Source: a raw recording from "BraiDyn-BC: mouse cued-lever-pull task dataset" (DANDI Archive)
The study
25 water-restricted, head-fixed mice were trained over 15 sessions to pull a lever with the right forelimb within 1 s of a tone and hold it for water, during imaging of the dorsal cortex. Mice were also imaged at rest and, after training, under anaesthesia with sensory stimuli.

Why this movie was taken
It is one routine excerpt of many, not chosen for its content. Awake male VG1-GC#105 (VGluT1-Cre::Ai162, 147 days), day 15. GCaMP6s in excitatory neurons reports population calcium, not single cells, through intact skull. Left: blue-excited fluorescence, fixed contrast. Right: blue minus violet dF/F (reduces blood-flow signals; some remain on vessels), against each pixel's 25th percentile in this clip, -7.5% (black) to +42% (white). Olfactory bulbs top, visual cortex bottom, left hemisphere left. 199 frames, 0-59.4 s, each averaging 9 raw frames (about 0.3 s), so faster changes blur. Motion-corrected by the authors; bleaching uncorrected; no scale. Tones: 3.8 s (missed), 9.6 and 29.8 s (successful pulls); water 10.0 and 30.1 s. Many other pulls, e.g. 5.0-5.8, 16.5-17.2, 23.0-23.7, 35.1-35.8, 42.9-43.6, 55.1-56.1 s; licks accompany most.

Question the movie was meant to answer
How, if at all, does activity across the dorsal cortex relate to tones, lever pulls, licking, water and body movement?

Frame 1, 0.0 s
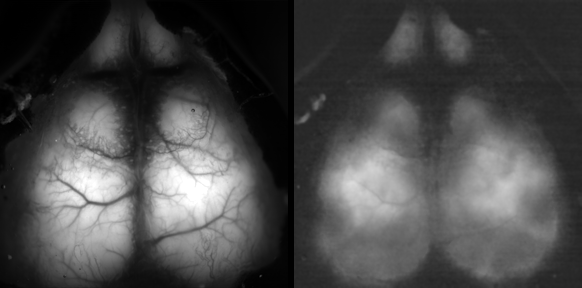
Excitatory neurons across both hemispheres and the olfactory bulbs carry GCaMP6s, so this skull-wide view reports the summed calcium of many cells, including their dendrites and axons, mostly from superficial layers. From front to back lie the bulbs, frontal motor cortex, the limb and trunk somatosensory areas, with face cortex at the lateral edge and barrel cortex just behind it, and visual cortex. In this mouse, right-whisker stimulation under anaesthesia marks the left barrel field; tongue-jaw cortex should lie about 1.4 mm ahead of it [PMC6859494]. Callosal and thalamic loops usually keep matching areas of the two hemispheres in step. From other work, a learned right-forelimb pull engages left motor and forelimb sensory cortex, but licking, posture and arousal recruit much of the dorsal cortex on both sides. The experiment asks which of these the tones, pulls and water bring out.

The cortex is already active before the first tone at 3.8 s. Central sensorimotor cortex stands up to about 28% above its own quiet level on both sides, slightly more on the left, while frontal cortex, visual cortex and the bulbs are raised by about 10-13%. Lick contacts begin at 0.2 s without a pull, so mouth movement is a likely driver, with the slow GCaMP6s decay of an earlier event as the alternative. The slight left bias does not prove right-forelimb use. The dark lines over bright cortex are vessels, where blood correction is incomplete.

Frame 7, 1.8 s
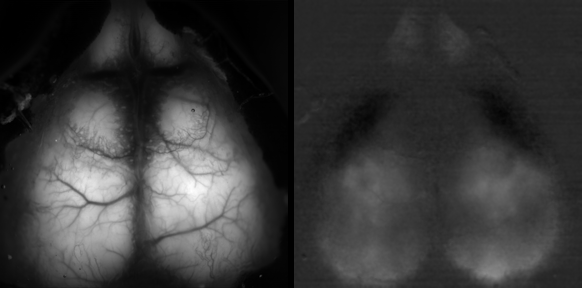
The excitatory network is winding down from its earlier active state, before any tone has sounded. Sensorimotor cortex stays high for about the first second, then falls quickly on both sides after about 1.2 s, and frontal cortex and the bulbs dim with it. Lick contacts run from 0.2 s through this fall, with no pull, so the decline is not the end of the licking bout. A drop in body movement or arousal, stretched by GCaMP6s decay, is more likely; a shared residual blood-flow component could add to it. Visual cortex, by contrast, climbs strongly at first, the right side roughly doubling to about 24% by 0.9 s, and fades later, leaving its right posterior edge among the most active areas.

By 1.5 s a band of anterolateral frontal cortex on each side sinks below its own low reference and then deepens. In other mice, this region includes orofacial and licking-related cortex, but a pause in mouth movement fits poorly while lick contacts continue, so overcorrection for blood at these dim margins becomes the better guess. The early left bias quickly evened out, weakening the right-forelimb reading.

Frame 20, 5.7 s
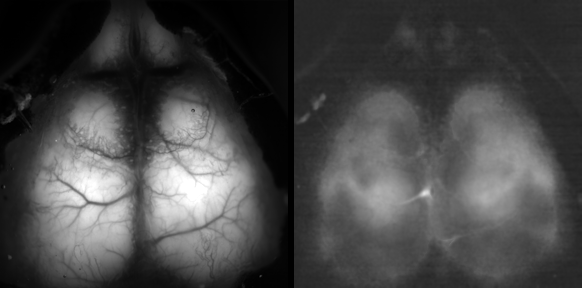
Excitatory cortex goes through two bilateral bouts separated by a deep trough. Before the tone, activity builds through frontolateral cortex from 2.4 s and peaks near 3.0 s, strongest at the lateral edge in probable face (tongue-jaw) cortex, then collapses by 3.6 s. This overlaps the last lick contacts at 2.7 s, with no pull recorded, so orofacial movement is the likely driver.

Around the missed tone, only visual cortex is active: it brightens most on the right, to about 12% at 3.9 s. That rise began at 3.3 s, so the tone did not start it. The rest of cortex sinks below reference by 4.5 s, with no broad tone response. The anterolateral band falls about 1.5 s after its own peak, while lick contacts are absent; a pause in mouth movement or delayed, overcorrected blood flow would both fit.

With the pull at 5.0 s and licking from 5.1 s, both hemispheres rise together, and by 5.7 s probable limb and trunk sensory cortex dominates, with face and frontal cortex next. The bulbs rise briefly at 5.1 s and fall back by 5.4 s. The near symmetry suggests posture, licking and arousal join the right forelimb's contribution. The flaring midline vein and its branch reflect residual blood or motion signal, not neurons.

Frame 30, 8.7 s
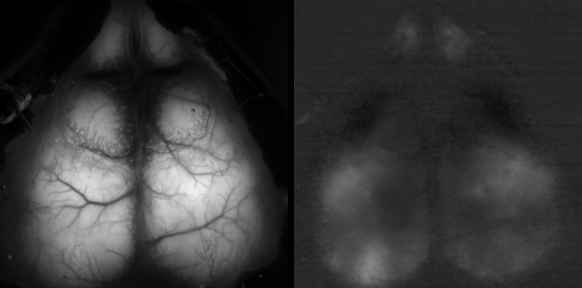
After the pull ends at 5.8 s, licking continues to 7.6 s and excitatory activity shifts from a broad bilateral state toward face and body sensory areas. Probable face cortex peaks on both sides near 6.3 s, the bulbs peak at about 6.6 s, and frontal motor cortex fades by 7.2 s. Tongue and jaw movement is therefore a likely driver of the face activity, while sniffing could raise the bulbs, though it is not recorded.

Somatosensory cortex stays active until 8.1 s, more strongly and broadly on the right, then declines within about a second of the last lick. That is too long for GCaMP6s decay from the pull alone, and the side is opposite to that expected for right-forelimb feedback, so mouth movement or left-sided body input is more likely. By 8.7 s the network has largely collapsed before the next tone, and the anterolateral band is again below reference, as would follow from the end of licking or from overcorrected blood. From about 8.4 s left visual cortex shows a focal, one-sided rise, suggesting local activity rather than global arousal.

The vein flare vanished by 6.0 s, favouring motion over slow blood change.

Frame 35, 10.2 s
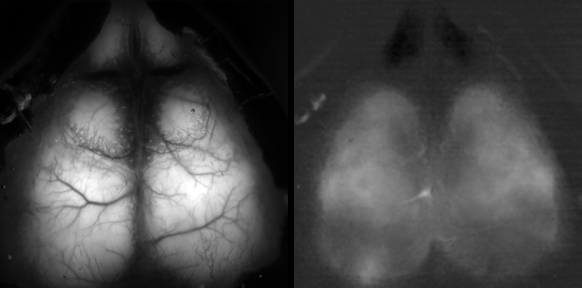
The excitatory network goes from a second deep quiet, slightly shallower than that at 4.5 s, to a broad bilateral rise around the successful trial. Until 9.3 s, with no licks and little body movement, sensorimotor cortex keeps fading and the anterolateral band sinks far below reference. Left visual cortex instead brightens at its posterior focus to about 16%, while the right rises only briefly at 9.0 s and fades, so this is not a uniform loss of arousal.

In the frame that begins at the 9.6 s tone, the band and sensorimotor cortex are still low. By 9.9 s, after the pull began at 9.7 s, both hemispheres have risen, and by 10.2 s probable face and limb sensory cortex are strongest, with frontal motor cortex active too. The missed tone evoked nothing this broad, so the pull, licking from 10.0 s or task engagement probably drives most of it; tone, pull and water fall too close together to separate. Near symmetry again hides any right-forelimb share.

The bulbs were already slipping below reference before the tone and stay low as cortex rises, perhaps from altered sniffing or overcorrected blood. The vein flare returns with this pull, again suggesting residual motion or blood signal.

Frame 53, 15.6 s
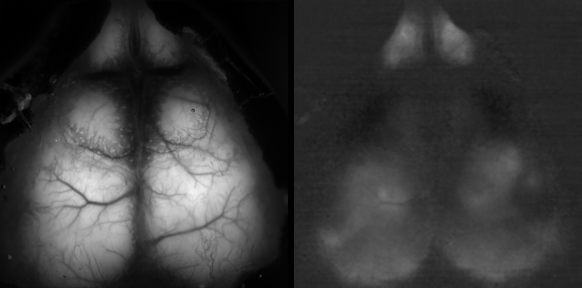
After the reward, excitatory activity concentrates from the broad trial response into paired sensorimotor areas while the mouse keeps pulling until 11.4 s and licking until 14.4 s. From 10.5 s, and most intensely at 11.1 s, the left hemisphere leads in a compact focus in probable forelimb somatosensory cortex. This is the first left bias placed and timed as expected for right-forelimb feedback, though one trial cannot prove it. By 12.0 s both sides match at about 40%, the strongest activity yet, and it extends back and medially into probable hindlimb and trunk cortex, suggesting whole-body posture or movement alongside drinking; body movement is also at its highest so far. It stays strong through 12.9 s, while frontal cortex fades.

Two further pulls, at 13.2-13.7 and 14.3 s, follow. The left forelimb focus again exceeds the right during the first, and by 14.7 s frontal and visual cortex have risen again on both sides. The vein flare returns with them. By 15.6 s, after licking stops, most of this has collapsed and the anterolateral band is below reference, as after earlier bouts.

The bulbs peak at 12.9 s and again near 15.0 s, each after a cortical high, then outlast the collapse, perhaps with sniffing.

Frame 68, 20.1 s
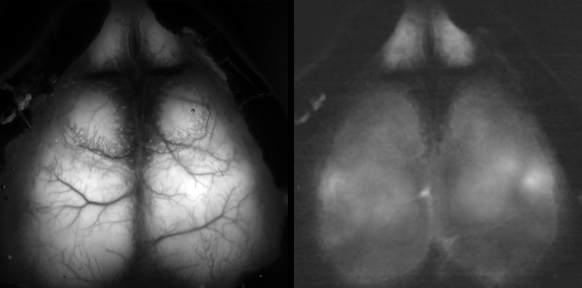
Excitatory cortex cycles twice from near-silence to broad activity, each time with an untoned, unrewarded pull and licking. After the trough at 16.2 s, the pull at 16.5-17.2 s coincides with paired foci in probable limb, trunk and face somatosensory cortex by 17.1 s. Movement and its feedback are therefore plausible drivers without reward, but the right side is slightly stronger, so the left bias at 11.1 s is not repeated. The bulbs are near reference at 17.1 s, then surge by 18.0 s, later than cortex, perhaps through sniffing.

By 18.6 s nearly all cortex has collapsed, faster than GCaMP6s decay readily explains, so residual blood or motion signal probably contributes. The anterolateral band darkens with it, only 0.6 s after the 18.0 s high, which weakens a fixed 1.5 s delay.

Activity then rebuilds with the pull at 18.9-19.4 s and licking from 18.9 s. At 20.1 s it is strongest at the right lateral edge, ahead of the barrel field and at the expected place of tongue-jaw sensory cortex [PMC6859494], with a weaker left partner; continued licking is thus a better guess than whisking. The vein flares at 16.5 s as the first pull starts, is gone while the foci persist at 17.1 s, and returns with the second.

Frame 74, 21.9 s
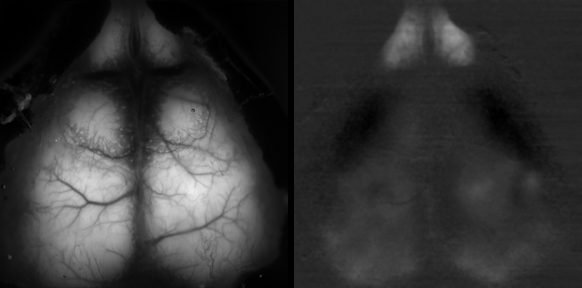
The excitatory network ends its lick-and-pull bout by dropping out region by region rather than all at once. Through 20.7 s, just after the last lick contact at 20.6 s, probable right tongue-jaw cortex stays strongest, joined by a second right focus in probable face or forelimb somatosensory cortex. Mouth movement remains the better guess for the lateral pair, although why the right side is stronger is unclear. The weaker left lateral focus fades by 21.0 s, and the anterolateral bands start to sink from about 21.0-21.3 s. Probable limb and trunk cortex holds on both sides to 21.3 s, then falls sharply, leaving a faint right-sided remnant.

Visual cortex rises modestly by 21.3 s, more on the left, and keeps a posterior trace, again arguing against uniform loss of arousal. The bulbs keep climbing to a peak at 21.3 s, about 0.3 s after the cortex-wide high, then fade more slowly.

The left branch vein turns from bright near 20.4 s to dark by 21.6 s, so residual blood signal probably deepens the collapse. The bands are still sinking at 21.9 s, over a second after licking stopped, which fits both an orofacial pause and delayed overcorrection.

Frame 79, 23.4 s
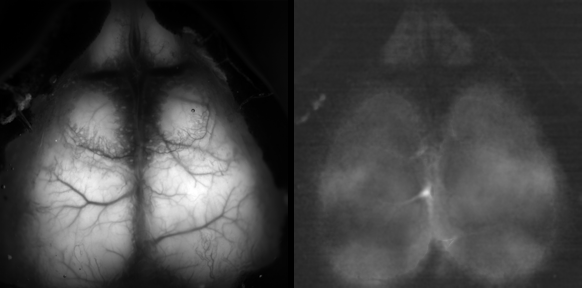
Excitatory cortex sinks into another deep trough, then rises broadly with the untoned pull at 23.0 s. Both right sensory remnants fade by 22.5 s, while small foci persist in visual cortex on both sides. The anterolateral bands stay far below reference until 22.8 s, in a stretch without licking from 20.6 to 23.1 s. They recover by 23.1 s and stand above reference by 23.4 s, just as lick contacts resume. Such a rapid reversal suggests returning orofacial or motor drive, or a movement-related signal, on top of any slow blood effect.

At 23.1 s visual cortex leads the rise, with lateral face cortex next. At 23.4 s probable face cortex is strong on both sides, somewhat broader on the right, with frontal cortex weaker. Again no left bias isolates the right forelimb; licking, posture and arousal are probable contributors. The bulbs fade steadily through both trough and rise, so they do not share the cortex's timing.

The vein flare returns as material outside the brain also brightens, favouring movement and making the raised midline cortex hard to interpret.

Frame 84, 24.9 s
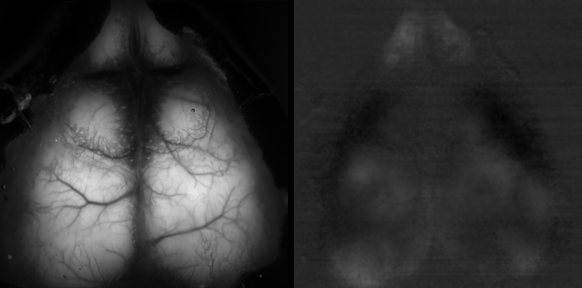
As the pull ends at 23.7 s, excitatory activity moves inward from probable face cortex to paired limb and trunk somatosensory areas. The lateral edges, still strong at 23.7 s, fade by 24.0 s, while the inner foci hold to 24.3 s, stronger on the right. Activity followed a similar face-to-body order after the rewarded tone, so it does not require tone or water. Lick contacts continue through this whole interval, so the shift does not mark the end of licking; posture and limb feedback from the pull probably outlast its start. The right bias again fails to isolate the right forelimb.

Frontal cortex dims first, then the inner foci drop sharply by 24.9 s, leaving a small left remnant in probable forelimb sensory cortex. The anterolateral bands plunge too, only about 1.2 s after the broad high at 23.7 s and with licking still recorded. This fall also outpaces typical GCaMP6s decay, so blood overcorrection is likelier here than an orofacial pause, unless licking paused briefly within the bout.

The bulbs brighten by 24.0-24.3 s, after the pull, as around 18.0 s, perhaps with renewed sniffing. Left posterior visual cortex also outlasts the collapse. The vein flare mostly vanishes by 24.0 s while the foci persist, so movement artefact alone cannot explain them.

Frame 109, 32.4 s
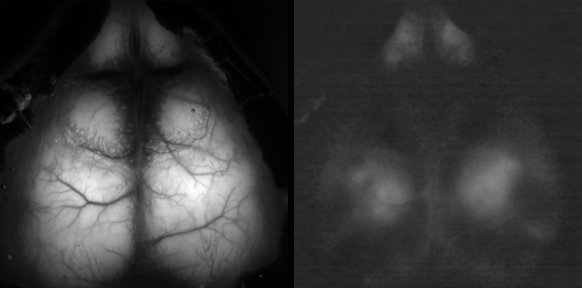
Excitatory cortex runs through another bout, an unusually deep quiet, and then the second rewarded trial. At 26.1 s both hemispheres are active, right sensorimotor cortex most, after brief untoned pulls at 25.1-25.3 and 25.9 s and licking to 26.0 s. By 27.3 s the anterolateral bands are far below reference. By 28.8 s these have recovered slightly above it, while somatosensory, barrel and visual cortex and the bulbs sink below. Licks are absent and body movement is at its lowest of the recording so far, so stillness with little sensory input probably contributes; delayed blood signal could add to it, and overcorrection would then not be confined to dim margins.

Around the tone and the pull at 29.9 s, by 30.0 s, frontal motor and lateral face cortex lead on both sides while limb cortex still lags. At 31.2 s, after water, activity has moved to sensorimotor cortex, and by 32.4 s to paired limb and trunk areas. The first rewarded trial followed a similar order, suggesting action and licking, then body feedback, but limb cortex here reaches only about half its earlier height, with a shorter licking bout. The right bias from 30.9 s fails to repeat the first trial's left focus.

The bulbs were low before this tone, so it did not cause their dip; they recover by 31.8 s, perhaps with sniffing. Paired foci again outlast the vein flare.

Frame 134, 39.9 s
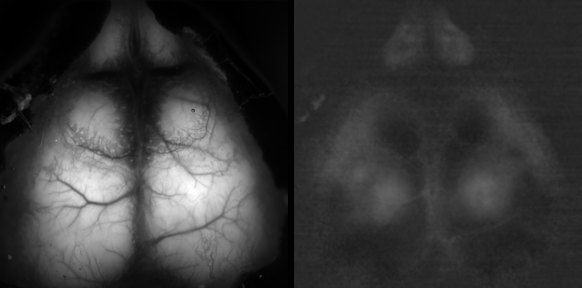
Excitatory cortex passes through three bouts separated by two posterior troughs. By 33.3-33.6 s activity has spread from the paired limb and trunk areas into both anterolateral bands, now about 10% above reference. The lick sensor has been silent since 32.0 s, so this is not spout licking; swallowing or other mouth movement is possible. It follows the body foci here, so the face-to-body order is not fixed.

At 34.8 s sensory and visual cortex and the bulbs are below reference, while the bands sit near it. The untoned pull and licks from 35.1 s bring a modest bilateral rise at once, frontal and face cortex first and limb cortex by 36.0 s, slightly fuller on the right, so again no left forelimb bias emerges. By 37.5 s posterior cortex has collapsed further, with visual cortex among the darkest areas. Little body movement, delayed blood overcorrection and slow uncorrected bleaching could all contribute.

At 37.8 s, with no pull or lick, a focus in probable right tongue-jaw sensory cortex appears with a weaker left partner and paired frontal spots, together resembling the linked sensory and motor tongue-jaw areas [PMC6859494]; an unrecorded jaw movement could drive it. Lateral frontal cortex recovers at 38.7 s, as an untoned pull and then licks start, and by 39.9 s compact, nearly symmetric limb and trunk foci and the bulbs are active. This front-to-body sequence thus accompanies a pull, without tone or water.

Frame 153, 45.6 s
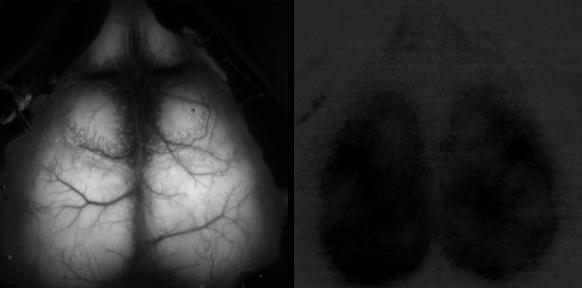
Excitatory cortex completes the bout that began with the 38.7 s pull, falls quiet, and repeats the cycle with the untoned pull at 42.9-43.6 s. By 40.8 s activity has spread from the limb and trunk foci into lateral sensory and frontal cortex as the bulbs brighten; nearly all of this has faded by 41.7 s.

Just before the pull, at 42.6 s, limb and trunk cortex is far below reference, most on the right, and the bulbs are low too. These foci were the most active areas about 2 s earlier, so delayed blood signal is a good candidate, although stillness could add to it. Frontal cortex is barely above reference, a weak hint of preparation or early movement.

From 42.9 to 43.2 s frontal and especially right lateral face cortex lead, as licking starts at 43.1 s. By 43.8 s sensorimotor cortex is active on both sides, with its peak in probable right face or forelimb cortex, on the same side as the pulling limb and so again the wrong side for its feedback. That focus lingers at 44.7 s while the bulbs rise late, as after earlier pulls. By 45.6 s nearly all cortex, including visual, is below reference. Such a uniform drop, with little body movement, suggests lowered arousal, but material outside the brain darkens too, so movement or blood signal may contribute.

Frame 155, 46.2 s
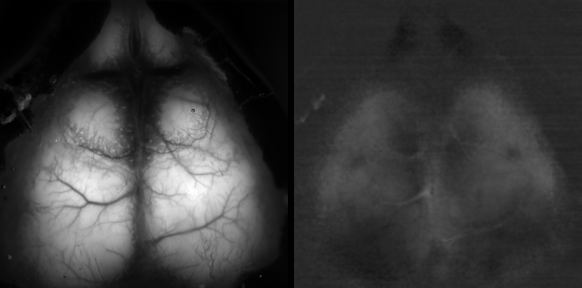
Excitatory cortex climbs out of its near-global trough from front to back as an untoned pull begins at 45.9 s, with lick contacts from 46.2 s. By 45.9 s frontal motor cortex is already slightly above its low reference on both sides, while visual cortex is still deeply below. By 46.2 s the modest rise covers frontolateral cortex and probable face and limb sensory cortex, but medial frontal and visual areas lag. The frontal lead resembles that at 38.7 s, another pull, and fits the start of forelimb and orofacial movement; near symmetry again gives no forelimb signature.

Most of the deficit disappears within 0.3 s, too fast for slow blood flow alone. Returning neural drive is plausible, but the vein flare and material outside the brain brighten too, so movement probably contributes. Small paired lateral patches stay dimmer than their surroundings, perhaps lingering blood overcorrection.

The bulbs darken at 45.9 s as cortex rises, much as around 10.2 s, and only partly recover by 46.2 s, again lagging the cortex.

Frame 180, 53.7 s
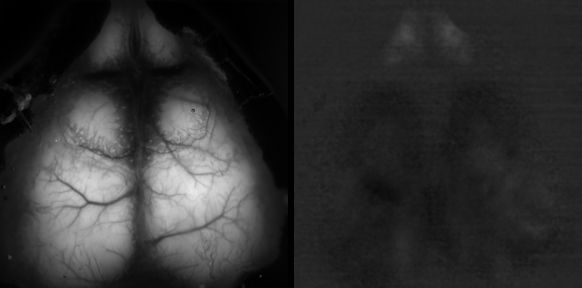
Excitatory cortex repeats the same cycle with three untoned, unrewarded pulls about 3 s apart, at 45.9-46.5, 49.4-50.0 and 52.0-52.5 s, each with brief licking. The frontolateral rise at 46.2 s gives way by 47.4 s to paired limb and trunk foci, slightly stronger on the right, while frontal cortex fades; nearly everything is quiet by 48.6 s. Broad bilateral activity returns at 49.8 s and 52.5 s, each time strongest in probable right face cortex ahead of the barrel field. Pull, posture and mouth movement are likely drivers.

A compact left focus in probable forelimb sensory cortex does stand out at 51.6-51.9 s, before the pull at 52.0 s and without a right partner. It sits where the left bias was at 10.5-11.1 s and could reflect the right forelimb moving or loading the lever early, but the other two pulls lack it and the right side dominates once the bout is broad.

The bulbs are low at each broad cortical rise and bright at 47.4, 51.0 and 53.4 s, as the cortex wanes. They seem linked to the same bouts with a delay, perhaps through sniffing after movement, or a shared blood or motion signal.

The vein flare accompanies the broad rises but is absent during the 47.4 s foci, so these are probably neural. By 53.7 s a left sensory patch beside the branch vein is below reference, probably with blood overcorrection contributing.

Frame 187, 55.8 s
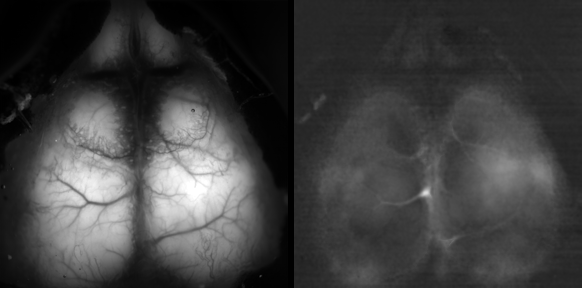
Excitatory cortex falls into a paired sensory trough, then rises around the untoned pull at 55.1 s, with frontal and face cortex ahead of limb cortex. Probable limb and trunk cortex sinks far below reference, left first at 54.0-54.3 s and both sides by 54.6 s, about 2 s after the 52.5 s bout. This repeats the 42.6 s pre-pull pattern; body movement is low, so stillness before pulling or delayed blood overcorrection both remain plausible.

Frontal cortex has meanwhile edged up by 54.6 s, a little more clearly on the left. That could be preparation for a right-forelimb pull, but it is weak and gone by 54.9 s. By 55.2 s frontal and lateral face areas on both sides are raised while limb cortex lags, before the vein flare is strong, favouring a neural contribution. Activity then broadens as licking starts, and by 55.8 s peaks in probable right face and forelimb cortex, again the wrong side for right-forelimb feedback. Small posterior visual foci also brighten, right first.

The bulbs are bright as the trough begins and slightly below reference just before and as cortex rises, supporting their delayed link to these bouts.

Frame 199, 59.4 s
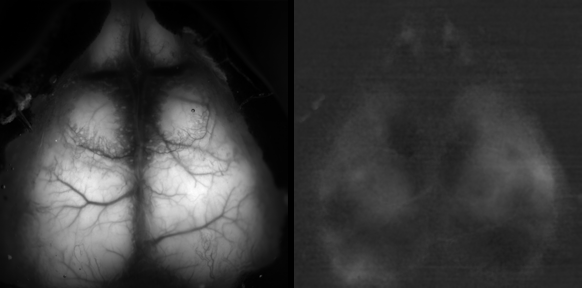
Excitatory cortex passes from the pull into body-sensory activity, falls quiet, then rises with another pull. At 56.4 s, just after the pull ends at 56.1 s, probable limb and face sensory cortex is active on both sides, again more on the right; by 57.0 s it narrows to paired limb and trunk areas as frontal cortex fades. The vein flare is already gone, so feedback from posture and limbs is likelier than motion artefact.

By 57.6 s a rim of lateral and posterolateral cortex surrounds a dimmer patch over the barrel field, as placed by whisker stimulation in this mouse, where whisker input may have fallen or blood overcorrection lingers. The left limb focus outlasts the right at 57.9-58.2 s, probably too late to be feedback from this pull. Nearly all cortex is quiet by 58.8 s.

The bulbs brighten by 56.4 s, peak near 58.5 s and drop by 59.4 s as right lateral face, left limb and left visual cortex rise, with the untoned pull from 58.9 s and licks from 59.0 s. This supports the delayed link. Across the clip, bilateral bouts follow pulling, licking and body movement more than tone or water, without a reliable right-forelimb signature.

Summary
Excitatory neurons of the dorsal cortex alternate between bilateral active bouts and quiet troughs, probably through shared movement, sensory and arousal drive carried by callosal and thalamic loops. Sensorimotor cortex starts active during licking at 0.0 s, face cortex peaks near 3.0 s, and all but visual cortex is low after the missed tone. Every recorded pull comes with or is followed by a bout, including those at 18.9, 38.7, 45.9, 49.4, 52.0 and 58.9 s. Exceptions without a pull include the licking at 0-3 s and small face and frontal foci at 37.8 s. Many bouts begin in frontal or lateral face cortex and end in paired limb and trunk areas, as at 23.4-24.3 and 55.2-57.0 s; 32.4-33.6 s reverses this. Deep troughs come at 4.5, 27.3, 37.5 and 45.6 s. Some falls outpace typical GCaMP6s decay, so residual blood or motion signal probably deepens them. Cortex-wide bouts reach about 9-18% in the first 21 s but only 4-7% after 30 s.

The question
The movie answers partly. Activity rises with pulls and licks, most of them untoned and unrewarded (17.1, 20.1, 23.4, 39.9, 46.2, 49.8, 55.8 s), so neither tone nor water is required. Body movement also tracks cortical activity over 2 s steps (correlation about 0.6). The single missed tone evoked no broad response (4.5 s), although 0.3 s averaging could hide a brief one; a visual rise then began before the tone. Rewarded trials rose broadly by 10.2 and 30.0 s, but tone, pull and water fall within half a second, and the second response was half the first in limb cortex. Licks accompany most pulls, so their effects cannot be separated; licking without a pull, at 0.2-2.7 s, coincided with activity too. Left forelimb cortex dominated during the first rewarded trial (10.5-11.1 and 13.2 s) and briefly before the pull at 52.0 s; averaged over pulls, the right side was slightly stronger.

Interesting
1. The bulbs follow the cortex by about 0.6 s, often low as it rises and bright as it wanes (dark at 10.2 s; bright at 18.0, 47.4 and 53.4 s), perhaps because sniffing changes after movement. The same delay appears in this mouse on day 3 and in another trained mouse. Confidence is high for the pattern and low for the cause. Record respiration and repeat with activity-independent GFP.

2. After pulls, lateral face cortex peaks at about 0.6-0.9 s and limb cortex at about 1.2 s on average, with or without reward (10.2-12.0, 23.4-24.3, 45.9-47.4 s). Orofacial action followed by postural feedback could explain it, though all areas start together within a frame or two. Confidence is moderate for the order, low for the cause. Align face and body video to many bouts, and silence frontal cortex.

3. Visual cortex is active while sensorimotor cortex is quiet: on the right at 3.3-4.5 s, and in a small left posterior focus at 8.4-10.2 s that outlasts sensorimotor activity again at 24.9 s. Local visual or eye-movement input could drive it. Confidence is low, as blood signal could contribute. Map retinotopy, track both eyes and compare in darkness.

